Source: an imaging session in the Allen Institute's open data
# VIP cells on a first day with new pictures: novelty fades in minutes, while reward or running keeps a repeated picture effective

Thirteen VIP interneurons in a mouse's primary visual cortex met eight pictures for the first time. They answered the flashes strongly at first, as VIP cells are known to do with new pictures, and more weakly within minutes. Their response also died away within seconds whenever one picture was repeated. A drop of water briefly revived it, without restoring its early strength. Over 40 minutes the cells strengthened a habit usually reported for long-familiar pictures, a climb in activity when a flash is left out.

Then, 42 minutes in, the mouse began to run, and soon afterwards it gave up the task. This unplanned switch exposed a division of labour. Six cells rose onto a plateau and stayed there. Three others, which had responded most to the first sight of each picture, went on firing in isolated bursts. All of this comes from one session in one mouse.

## The cells and the experiment

VIP cells, named for the vasoactive intestinal peptide they make, are inhibitory neurons that mainly inhibit other inhibitory neurons. Their chief targets are somatostatin cells, which restrain the excitatory pyramidal cells and also inhibit VIP cells in return. Active VIP cells can therefore loosen a brake on the cortex. Earlier work shows that they are recruited by locomotion and often suppressed by high-contrast patterns (Millman and colleagues, eLife 2020). Neither somatostatin nor pyramidal cells were recorded here, so the mechanisms offered below are inferences.

The cells lay 175 µm deep, in upper layer 2/3, in a four-month-old female. Two-photon imaging of the calcium indicator GCaMP6f followed them 31 times a second. Activity is given as a percentage of each cell's resting fluorescence, after subtracting the surrounding glow. A "flash response" is the rise over roughly the first third of a second. Values after ± and error bands are standard errors.

The mouse had learned, on other pictures, to lick for water when a repeating picture changed. Each flash lasted 250 ms and was followed by 500 ms of grey. I call the series of flashes between two changes a "turn". About 4% of flashes were omitted. Five minutes of grey screen came before and after the hour-long task, and ten showings of a 30-second film ended the session.

For 42 minutes the mouse sat nearly still. After five opening changes that came with free water, it caught 75 of 100. It also licked impulsively about every four seconds, and on 5 of 14 sham changes. From minute 46 it ran at an average of 28 cm/s, with a pupil 41% wider, and answered none of 87 changes. Running and arousal cannot be separated here.

## Running lifts six cells onto a plateau

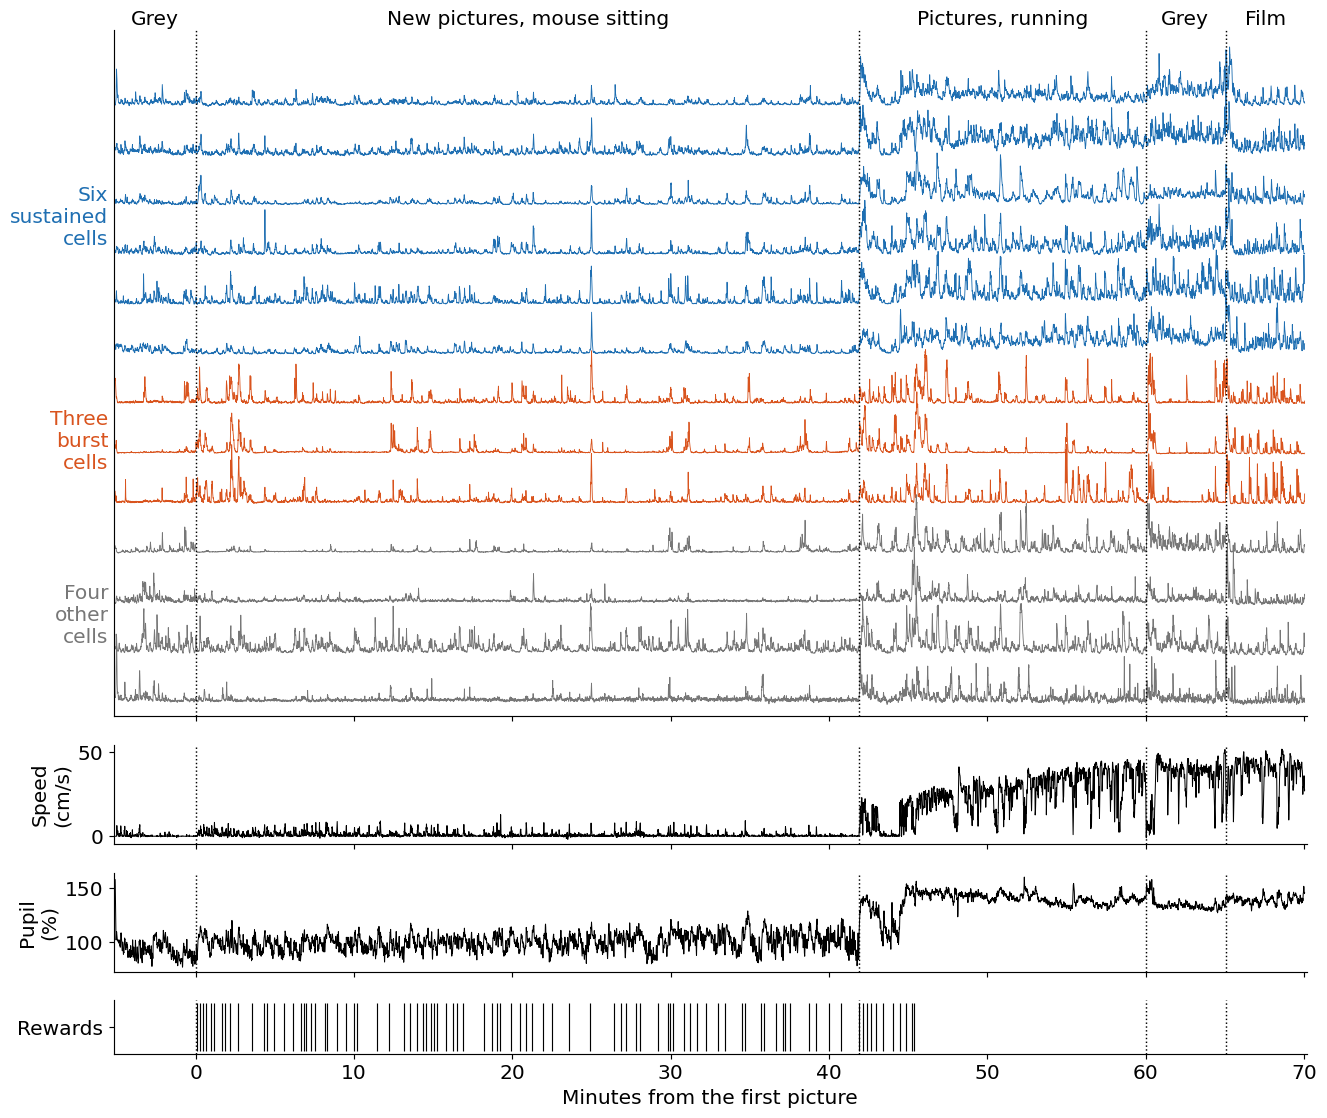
*All 13 cells, each scaled to its own peak, above the mouse's behaviour. Pupil diameter is relative to its average while the mouse sat.*

All but one cell were more active during running, but only six stopped returning to rest. These "sustained cells" went from an average of 41% above rest to 248%. Even their quietest tenth of the time reached 30–207% above rest, whereas the same floor in the other seven cells was at most 4%. The plateau persisted on the grey screen after the task, so it needed no pictures. Nor did it depend on giving up: the cells averaged about 360% in the first running bouts, while the mouse was still catching 10 of 12 changes.

The same six cells had already stood apart while the mouse sat. They best followed the small fluctuations of the pupil, with correlations of 0.43–0.53 against 0.05–0.28 for the rest. Once the mouse was running, the population's activity was unrelated to how fast it went (correlation −0.06), although it still followed the pupil (0.34).

Three "burst cells" changed little on average, from 38% to 57% in steady running. They tended to fire together, with correlations of 0.55–0.68 during sitting against 0.39 for the average pair, although they lay 67–227 µm apart. The remaining four cells fitted neither description.

Focus drift is an unlikely source of the plateau. When the mouse rested briefly near minute 44, the sustained cells fell back to an average of about 60%, at times reaching rest, then rose again as it resumed. The plateau probably reflects a steady arousal signal, such as acetylcholine, to which some cells are more sensitive than others. Molecular subtypes of cortical interneurons are known to differ in both state dependence and acetylcholine receptors (Nature 2022, PMC9279161). Whether these groups are such subtypes is a guess.

## Three cells mark the first sight of a picture

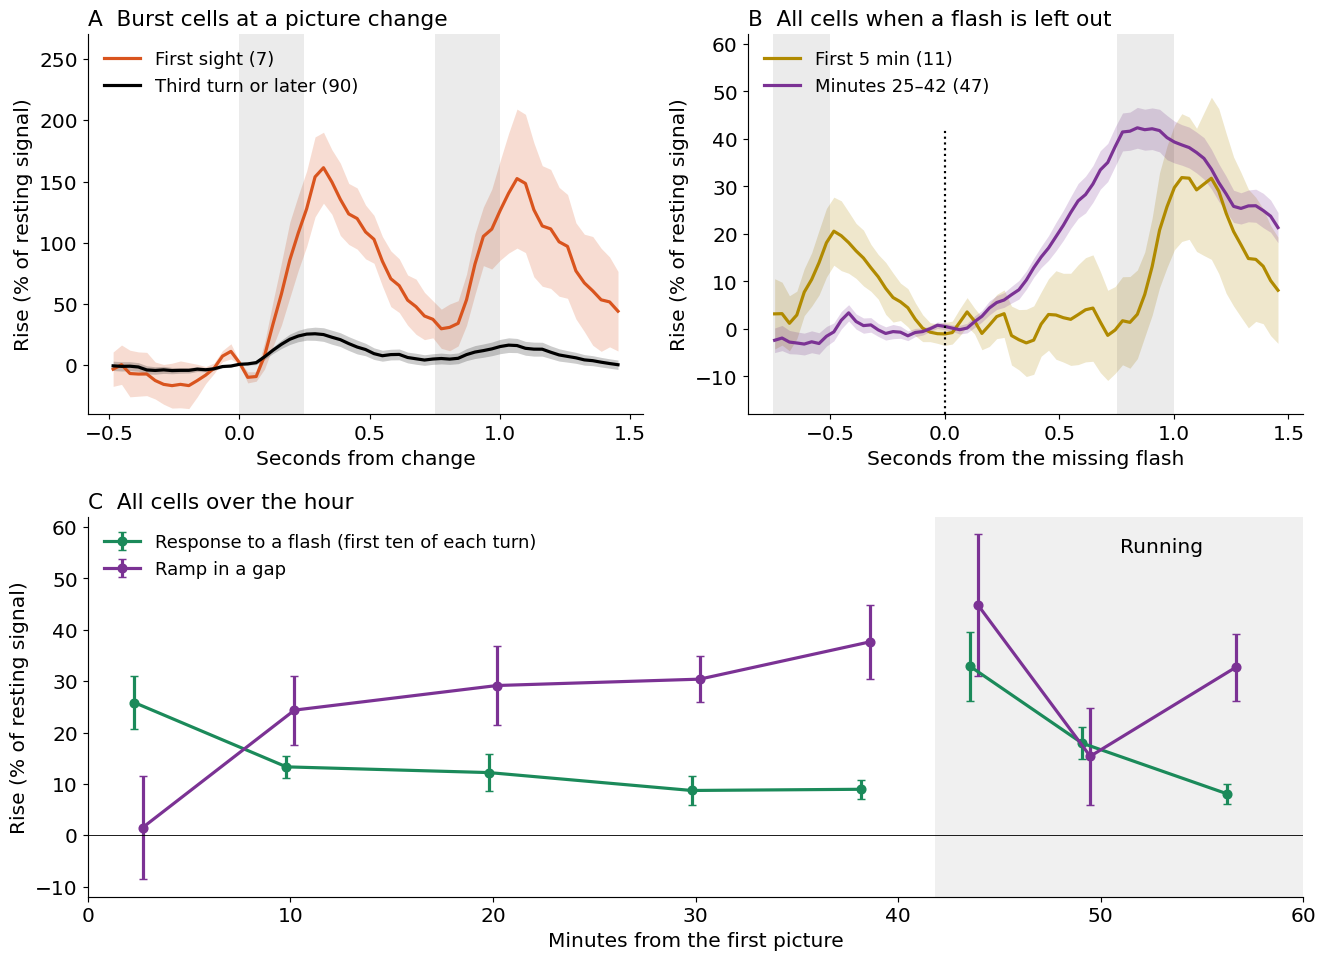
*Grey bars in A and B mark flashes, and brackets give numbers of events. Decay from earlier activity lowers the measured rises. The shaded part of C begins with the first running bout.*

When the picture changed, the population began to respond after about 0.1 s and peaked at 0.3 s, ahead of the typical lick at 0.44 s. All 13 cells took part. On the seven changes that introduced a picture for the very first time, however, the burst cells rose by 142 ± 29%. On a picture's second turn they rose by 64%, and on later turns by 23 ± 5%. The sustained cells barely made this distinction, at 25% for first sights and 19% later.

For all seven pictures, the burst cells' first response exceeded their later average (p < 0.001 against random turns of the same pictures). But all first sights fell within the opening three minutes, four of them with free water, so general early excitement is a rival explanation. The nine returns of a picture in the first five minutes argue partly against it. They drew only 47 ± 28%, although the contrast with first sights is borderline (p = 0.055) and the opening picture drew a very large response when it returned 15 seconds into the task. The burst cells also answered changes more strongly again, at 61%, when running began. They favour new things without being pure novelty detectors.

A plausible mechanism is excitation from pyramidal cells that weakens, picture by picture, within one or two turns.

## A ramp in the gaps grows as the session goes on

In this task, VIP cells have been reported to be driven by novel pictures and to do little during their omission. With pictures seen thousands of times, they are instead suppressed by flashes and ramp up during omissions (Garrett and colleagues, eLife 2020). The cells here shifted towards the second pattern within a single sitting.

In the first five minutes, an omitted flash was followed by a rise of only 2 ± 10% over 11 omissions. In minutes 5–15 the rise was 24%, and in minutes 25–42 it was 33 ± 4% over 47 omissions. By then activity climbed steadily through the gap and levelled off as the picture returned. Ten of the 13 cells ramped reliably during sitting, and the ramp was as large when the mouse did not lick.

The flat start is partly deceptive, because four early gaps began while the signal was still high from preceding activity. Gaps that began below 50% above rest gave 19 ± 13% in the first five minutes and 29 ± 4% in minutes 25–42, so a ramp may have been there from the outset. Its growth was gradual, with a rank correlation with time of 0.36 that changed little after allowing for picture, pupil, speed and preceding activity (p < 0.01). Familiarity cannot be separated from time in the task.

Over the same period, the average response to the first ten flashes of a turn fell from 26% to 9%. Much of that loss was the passing of the first sights, since returning pictures drew only 15% even in the first five minutes. The fall was clear in fluorescence but not in an estimate of the underlying firing.

The shift was incomplete. Most cells continued to be excited by pictures, and only two, both sustained cells, dipped with each repeated flash during running. The onset of running also lifted the flash response back to 33%, from which it sank to 8% by the end of the task. The ramp was large at that onset too, at 45%, so the two do not simply trade off. During steady running the sustained cells kept the ramp (32%), while the burst cells showed none (−9%).

The ramp need not be a prediction of the missing picture. Electrical recordings from visual cortex in this task suggest that such ramps are a continuing after-effect of the previous flash (Science Advances 2025, PMC12094227). My guess is that, as excitation by a picture weakens, the inhibition it recruits comes to dominate, and the ramp is the cells' recovery from that inhibition.

## Reward reopens a response that repetition has closed

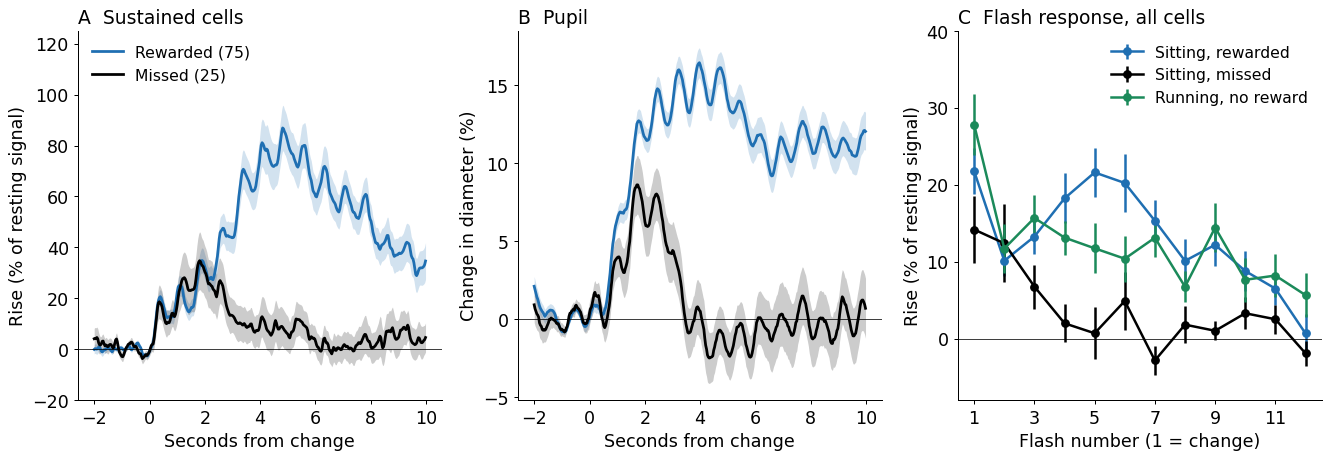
*Changes that earned water, compared with missed changes, while the mouse sat. Panel C adds the later running period.*

In the sitting mouse, VIP cells adapted almost completely to a repeating picture. The changed picture raised the population by 22%, but flashes from the thirteenth onward raised it by only 1%. The response to the change itself did not reliably distinguish caught from missed changes (22% against 14%, p = 0.28), although 17 of the 25 misses were merely late licks.

What happened next did distinguish them. After a miss, the flash response was gone by the fourth flash. After a reward, it first halved and then grew back, so that the fifth flash evoked as much as the change had. Flashes five to eight averaged 16% after rewards and 1% after misses. Running had a similar effect without any water: the same flashes evoked 11%, and responses persisted beyond the twelfth flash. Reward did not undo the slower fading over the session, for the revived response itself shrank from 33% in the first five minutes to 7% in minutes 25–42.

Underneath the revived responses, the sustained cells carried a slow wave. Three to six seconds after a rewarded change they stood 71 ± 8% higher than before it, against 9 ± 6% after a miss. The wave peaked at 5 s, well after the licking ended at about 3.4 s, and had half subsided by 8.6 s. The difference held when rewarded and missed trials were compared within the same picture (p < 0.001). All six sustained cells showed it, as did two of the other seven.

Brief unrewarded bouts of licking produced no wave. The mouse did shuffle on its wheel while drinking, but the wave was still 62% on the half of trials with the least movement. Arousal remains a good explanation, because the pupil widened by 14% over much the same period.

The wave also depended on the picture. It ranged from 19% with the least effective to 116% with the most, on only 6 and 12 trials, one of them exceptionally large. Pupil dilation varied with the picture too, from 7% to 18%, and may explain part of this dependence.

Reward is known to recruit VIP cells across the cortex, and slow responses are especially common in visual cortex (eLife 2022, PMC9683790). Here reward seems to act partly by amplifying visual input. A likely mechanism is that arousal brings the cells near enough to threshold for a weakened input to work again. The indicator may exaggerate this, since it can report added spikes more strongly when calcium is already raised.

## The cells differ in their preferences but share two weak pictures

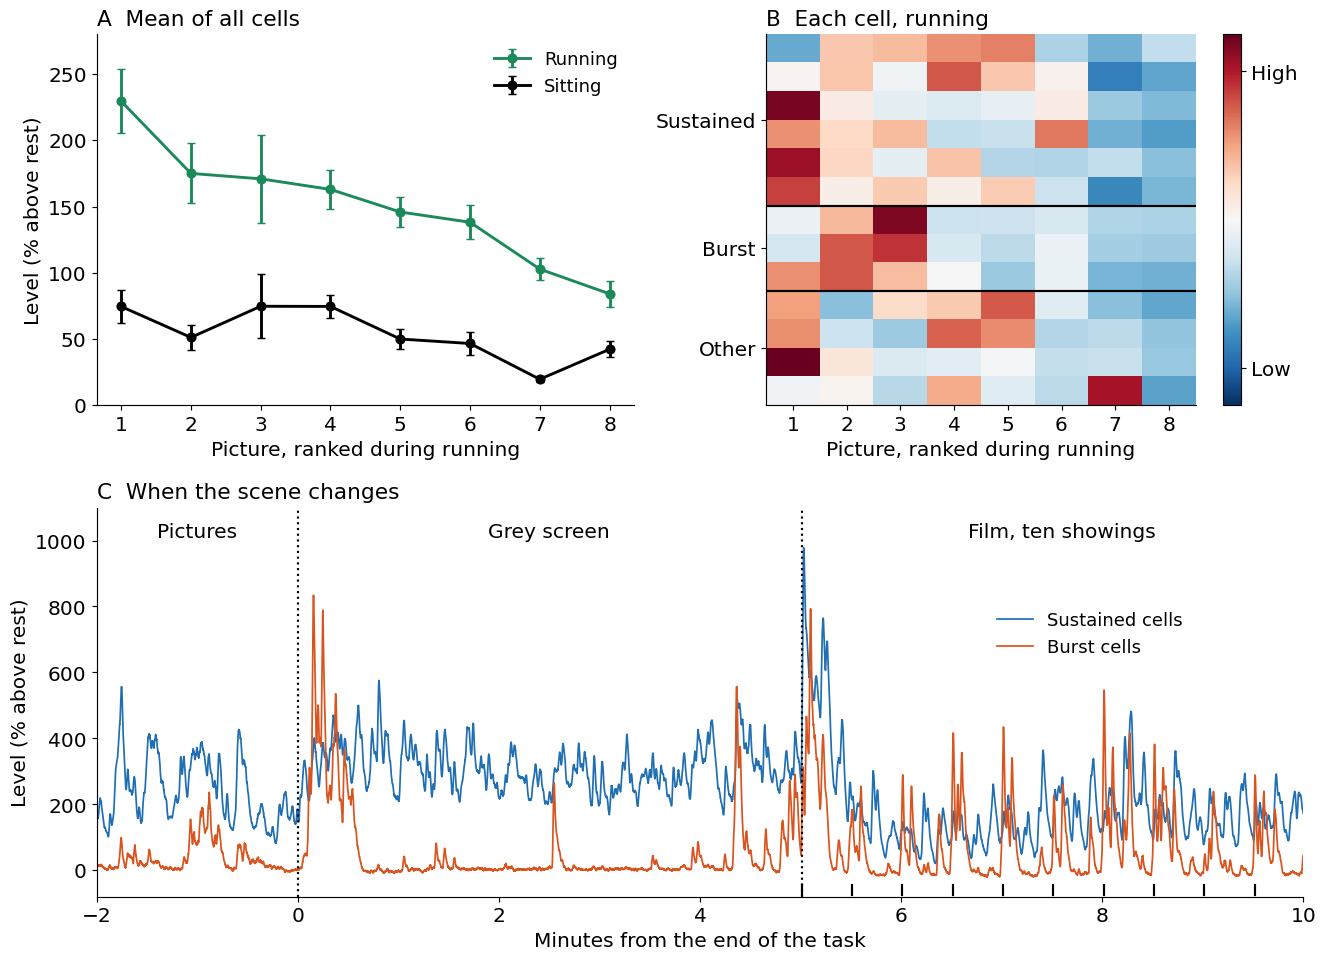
*A and B show activity during flashes two to ten of a turn; colours in B are scaled within each cell. Ticks in C mark the start of each film showing.*

Although strongly governed by state, these cells carried considerable visual information. Ten distinguished among the pictures during sitting and nine during running. Five and eight still did so after allowing for pupil, speed and time. From the 13 cells' activity over one turn, the picture could be identified on 55% of held-out turns during sitting and 64% during running, where chance is 12.5%. Speed, pupil size and eye position together managed only 15%. Preferences partly survived the change of state: a readout learned during sitting was still right on 45% of running turns, once each cell's activity was rescaled to its new range.

During running, the 13 cells spread their favourites over seven of the eight pictures, though only five cells had a clear favourite. Ten were least active with one and the same picture, where their shared fluctuations alone would bring about six into agreement. That picture and one other ranked last in both states. The running population ranged from 84% above rest with its worst picture to 230% with its best.

For the sustained cells, seven of the eight pictures gave less activity than the plain grey screen did shortly afterwards, at 305%, and four did so reliably. My guess is that each cell has its own excitatory inputs while all share a source of picture-driven inhibition, plausibly the somatostatin cells. If so, how far VIP cells release the cortical brake depends on the scene as well as on arousal.

## Half-minute surges accompany a halt and the start of the film

When the flashes stopped for good, the burst cells rose from 37% above rest in the last two minutes of the task to 290% over the next 35 seconds. They averaged 25% for the rest of the grey period. However, the mouse had halted just before the flashes ended, and the bursts lasted until it ran steadily again. A still larger episode, about 370%, followed its last reward while the flashes carried on as usual. These cells may mark breaks in behaviour as much as changes on the screen.

The start of the film recruited everything. Each of the 13 cells was more active during the first showing than during any of the other nine. The population averaged 314% on the first showing, 79% on the second and 96% over all nine repeats. Pupil size hardly differed. The mouse ran more slowly at first, but an equally slow later showing reached only 150%.

After that first showing, the film held the sustained cells at 161%, about half their grey-screen level, although the mouse ran just as fast. Even quiet cells dimmed by about a tenth during the film, so part of this fall may be optical. All cells followed the film's content, with a median correlation of 0.86 between the averages of alternate showings. The film, standard in these sessions, was probably not new to the mouse. The surge therefore looks like a response to a change of context, followed in the sustained cells by the suppression that strong stimuli are known to produce. Each of these transitions happened only once.

## Distant cells part company on a blank screen

During the task, cells 26–380 µm apart shared fluctuations with no reliable dependence on distance, whether the mouse sat or ran. A local pattern emerged when it ran in front of the grey screen. Pairs closer than 120 µm kept an average correlation of 0.33, much as in the task, while pairs more than 250 µm apart fell to 0.05 (p = 0.001 against shuffled positions).

The gradient appeared in both halves of that period, with or without subtraction of the surrounding glow. It was weaker during the film and during the opening grey screen, when the mouse sat. Perhaps steady arousal and a blank screen remove the large shared fluctuations and uncover local inputs, or coupling among neighbouring VIP cells. With 13 cells and about four minutes of data, this finding is tentative.

## What this suggests about the circuit

In this patch of cortex, VIP cells were not a single arousal signal. One group tracked the animal's state, over seconds after a reward and over many minutes of running. Another fired in bouts, most strongly at first sights and around breaks in behaviour or scene. Both were shaped by the picture. The population stayed highly active after the mouse had stopped working, so high VIP activity did not mean attention to the task.

The groups were drawn by inspecting a small sample and may be the ends of a continuum. Resting brightness also drifted about threefold in some cells, so the order and timing of effects are firmer than their exact sizes. If these cells disinhibit their neighbours as VIP cells do elsewhere, a picture would get an easier passage through the cortex when first seen, again in the seconds after it earned a reward, and whenever the animal ran.

